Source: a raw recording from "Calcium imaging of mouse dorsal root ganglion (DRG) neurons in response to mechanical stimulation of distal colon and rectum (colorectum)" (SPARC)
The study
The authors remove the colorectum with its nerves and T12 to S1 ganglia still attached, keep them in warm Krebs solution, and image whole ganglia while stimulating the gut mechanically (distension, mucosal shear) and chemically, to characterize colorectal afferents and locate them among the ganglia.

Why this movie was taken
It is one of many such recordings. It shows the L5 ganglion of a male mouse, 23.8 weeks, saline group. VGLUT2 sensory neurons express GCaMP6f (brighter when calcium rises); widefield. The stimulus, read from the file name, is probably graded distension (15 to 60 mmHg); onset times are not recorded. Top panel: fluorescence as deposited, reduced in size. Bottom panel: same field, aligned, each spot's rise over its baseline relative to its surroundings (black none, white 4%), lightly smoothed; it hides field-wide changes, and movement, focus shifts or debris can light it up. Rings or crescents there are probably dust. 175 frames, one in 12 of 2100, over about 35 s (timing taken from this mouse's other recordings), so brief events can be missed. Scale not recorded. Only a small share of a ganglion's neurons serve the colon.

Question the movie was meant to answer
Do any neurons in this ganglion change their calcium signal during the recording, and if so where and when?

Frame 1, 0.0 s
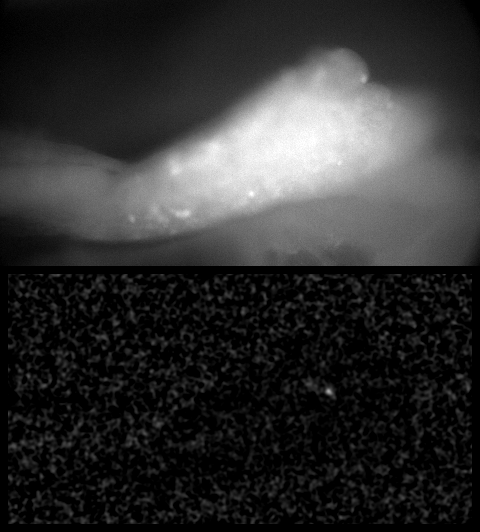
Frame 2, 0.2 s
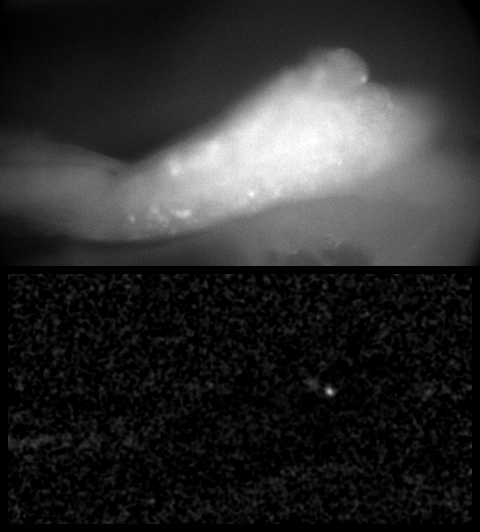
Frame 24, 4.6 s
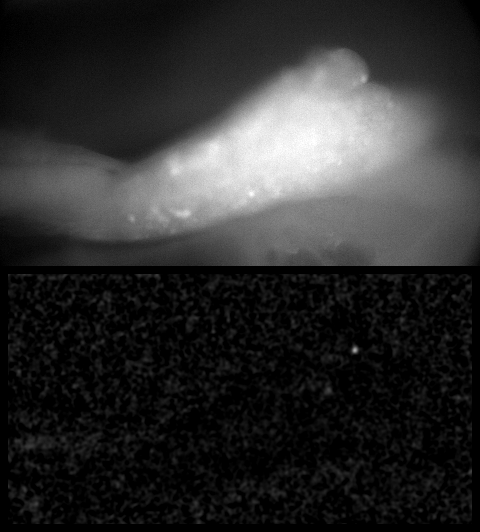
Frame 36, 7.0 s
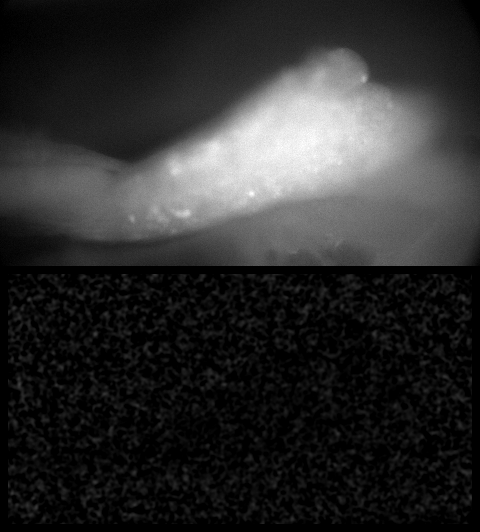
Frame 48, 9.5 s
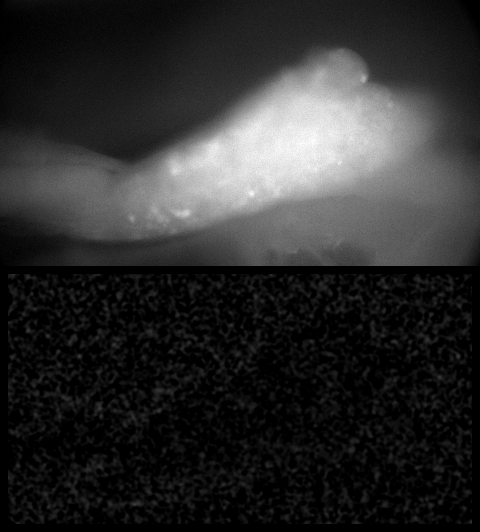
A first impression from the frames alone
Almost all firing comes from one tight neighbourhood of somata. Laid side by side, the first neuron, its fainter neighbouring patch, the adjoining deep pair and the middle neuron lie within a few spot widths of each other. The softer cell and the lobe-base cell lie just outside this group. By eye the middle neuron is only about two spot widths from the first neuron, and the early faint patch is little more than one spot width from the middle neuron. This corrects my notes, which said 'several soma widths' and 'well away'. They are still separate positions, because the lobe-base spot stays fixed while the others differ. The rest of the ganglion, including its long narrow half, stays silent. In other DRG work, neighbouring somata can be coupled through satellite glia, gap junctions or released ATP, and such coupling increases after injury. Here it could mean coupled or locally irritated cells, shared peripheral territory, or only a patch that is shallower and better focused.

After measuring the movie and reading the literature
Close-lying active ganglion cells fire separately
In this one recording, four of six accepted active spots in a sensory ganglion lie close together, but they mostly light up at different times, and three other recordings of the same ganglion do not show the same tight group, so nothing here requires the cells to be coupled.

Missing first: coupling blockers, stimulus times, ganglion orientation, a no-stimulus control and a second L5 animal are not available, so cause is untested. What can be tested is position and timing in four recordings of one ganglion.

A ganglion holds many sensory cell bodies, few serving the gut. The first reader saw nearly all activity in one tight neighbourhood. In this recording that is largely right. Of ten detections inside the ganglion, I accept six as cells; four were set aside because they follow drift, and three of those lie in the 'silent' narrow half. Five of the six sit within 32 pixels of one point, closer than random positions, or visible soma-like blobs, would usually be (P 0.0006 over the whole ganglion, 0.01 within the wide half). With the three bright cells alone it is not significant (P 0.10).

The patch does not repeat: 1 of 5, 1 of 8 and 1 of 4 accepted sites fall there in the other recordings. Activity does favour the wide half, which is about 62% of the area: 24 of 28 detections by a uniform rule, 14 of 16 after removing edges and motion (P 0.006 and 0.027). That split was chosen afterwards, other splits reach P 0.10, and recordings may not be independent. Compact test spots are recovered equally in both halves, but blurred ones less well in the narrow half in three of four movies, so focus may contribute.

The close cells mostly take turns. The first neuron is up in frames 1-20, the deep spot first in 53-64, the middle neuron mainly in 117-159. Over 59 pairs, similarity does not significantly fall with distance. Against this, 2 of 15 pairs in the main movie are strongly correlated (0.89 and 0.74), short-range pairs have a slightly higher median, and the main-movie sites are unusually close even among this ganglion's sites (P 0.016). Each correlated pair rests on one slow event, and several traces also correlate with drift. Pooling frames makes a sequence look like a group, though it cannot create the positions.

Published clustered firing is simultaneous and linked to injury, with none evoked by vessel poking in normal isolated ganglia. The nearest paper opened found high-threshold colorectal cells clustered caudally in L6 but only seven cells in L5. The source text read gives no within-ganglion map.

I judge chance proximity of independent cells most likely (about 65%). What is left as new is small: a possible uneven placement of active cells in one L5 ganglion.

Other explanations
1) Coupling by satellite glia, gap junctions or ATP, for the group: about 5%. For: the 2 of 15 correlated pairs; the patch is not a symmetric halo of the first neuron. Against: sequential firing; no significant distance dependence; the patch re-lights at frames 106-108 without the first neuron. Each correlated pair rests on essentially one slow shared event, so shift P values are weak. Blockers not testable here.
2) Shared peripheral territory or afferent class: about 15%. For: caudal clustering of high-threshold colorectal cells in L6 (PMC6513768). Against: patch not repeated under the second distension or either shear recording. Orientation and stimulus onset unknown, so essentially untested.
3) Focus, depth or brightness: about 12% as the main cause, and a likely contributor. For: spacing in the other three movies is explained by brightness within the wide half (P 0.18-0.43); blurred 1.5% test spots are recovered less in the narrow half in three of four movies (main 0.24 against 0.42). Against: compact 1.5-2% test spots are recovered equally (main 0.92/0.92 and 1.00/1.00), the narrow half is sharper by my measure, and 39-55% of visible blobs lie there.
4) Drift or motion: about 2% for the six as a whole. Against: maximum shifts about 0.55 px, compact soma-like spots with several separate rises. For: the middle neuron's trace correlates 0.65 with drift, soft 0.50, first -0.62, patch -0.53, so slow drift cannot be wholly separated from slow signals.
5) Local irritation: about 1%. No direct test; active sites are not confined to one place across recordings.

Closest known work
Nearest, PMC6513768 (opened): same laboratory and indicator. Same: location of colorectal afferents within a ganglion; high-threshold muscular cells cluster caudally in L6, other classes widespread. Differs: only 7 of 791 cells (0.9%) were in L5, with no L5 map in the text read. Left as new: only a possible uneven placement of active cells in one L5 ganglion.
PMC12140901 (passages opened): simultaneous clustered firing in injured ganglia; vessel poking evoked none in 8 normal isolated ganglia. Differs: mostly sequential firing, saline mouse.
PMC12159162 (passages opened): neurons of the same type lie closer together in mouse DRG; no function measured.
PMC5017920 (Kim 2016, coupled activation): not in the open collection, title seen only in a reference list.
PMC11017743: search abstract only, spontaneous activity in L4.

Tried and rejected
Simultaneous planes for Lyr0_2 and Lyr1_2: motion correlates only 0.18 and 0.13, not shown. Saturation: under 1% of pixels in the brightest region. Symmetric scatter making the patch: other directions at equal distance are near zero early, except 0.17 at 180 degrees. Narrow-half insensitivity: rejected for compact spots of 1.5% or more, not for blurred or weaker ones. My first set of 17 sites was curated by hand and left out narrow-half detections at (229,119)/(231,118), (220,131), (243,198) and (240,197); the uniform rule of a check restores them and weakens the bias. The ganglion-edge pair at (229,119)/(231,118) recurs in two movies at frames 143-144 and looks like an edge effect, but r with motion is only 0.43 in one. The (301,82)/(301,91) pair in Lyr1_3, r 0.93 at 9 px, may be one large profile.
Could processing have produced the finding? A whole-movie maximum projection pools cells that fire at different times, so it makes a sequence look like one group; it cannot create the positions, which are also in raw ratios. The surround-subtracted panel suppresses broad, deep cells. One frame in 12 (0.2 s) plus smoothing cannot resolve fast synchrony or brief transients.

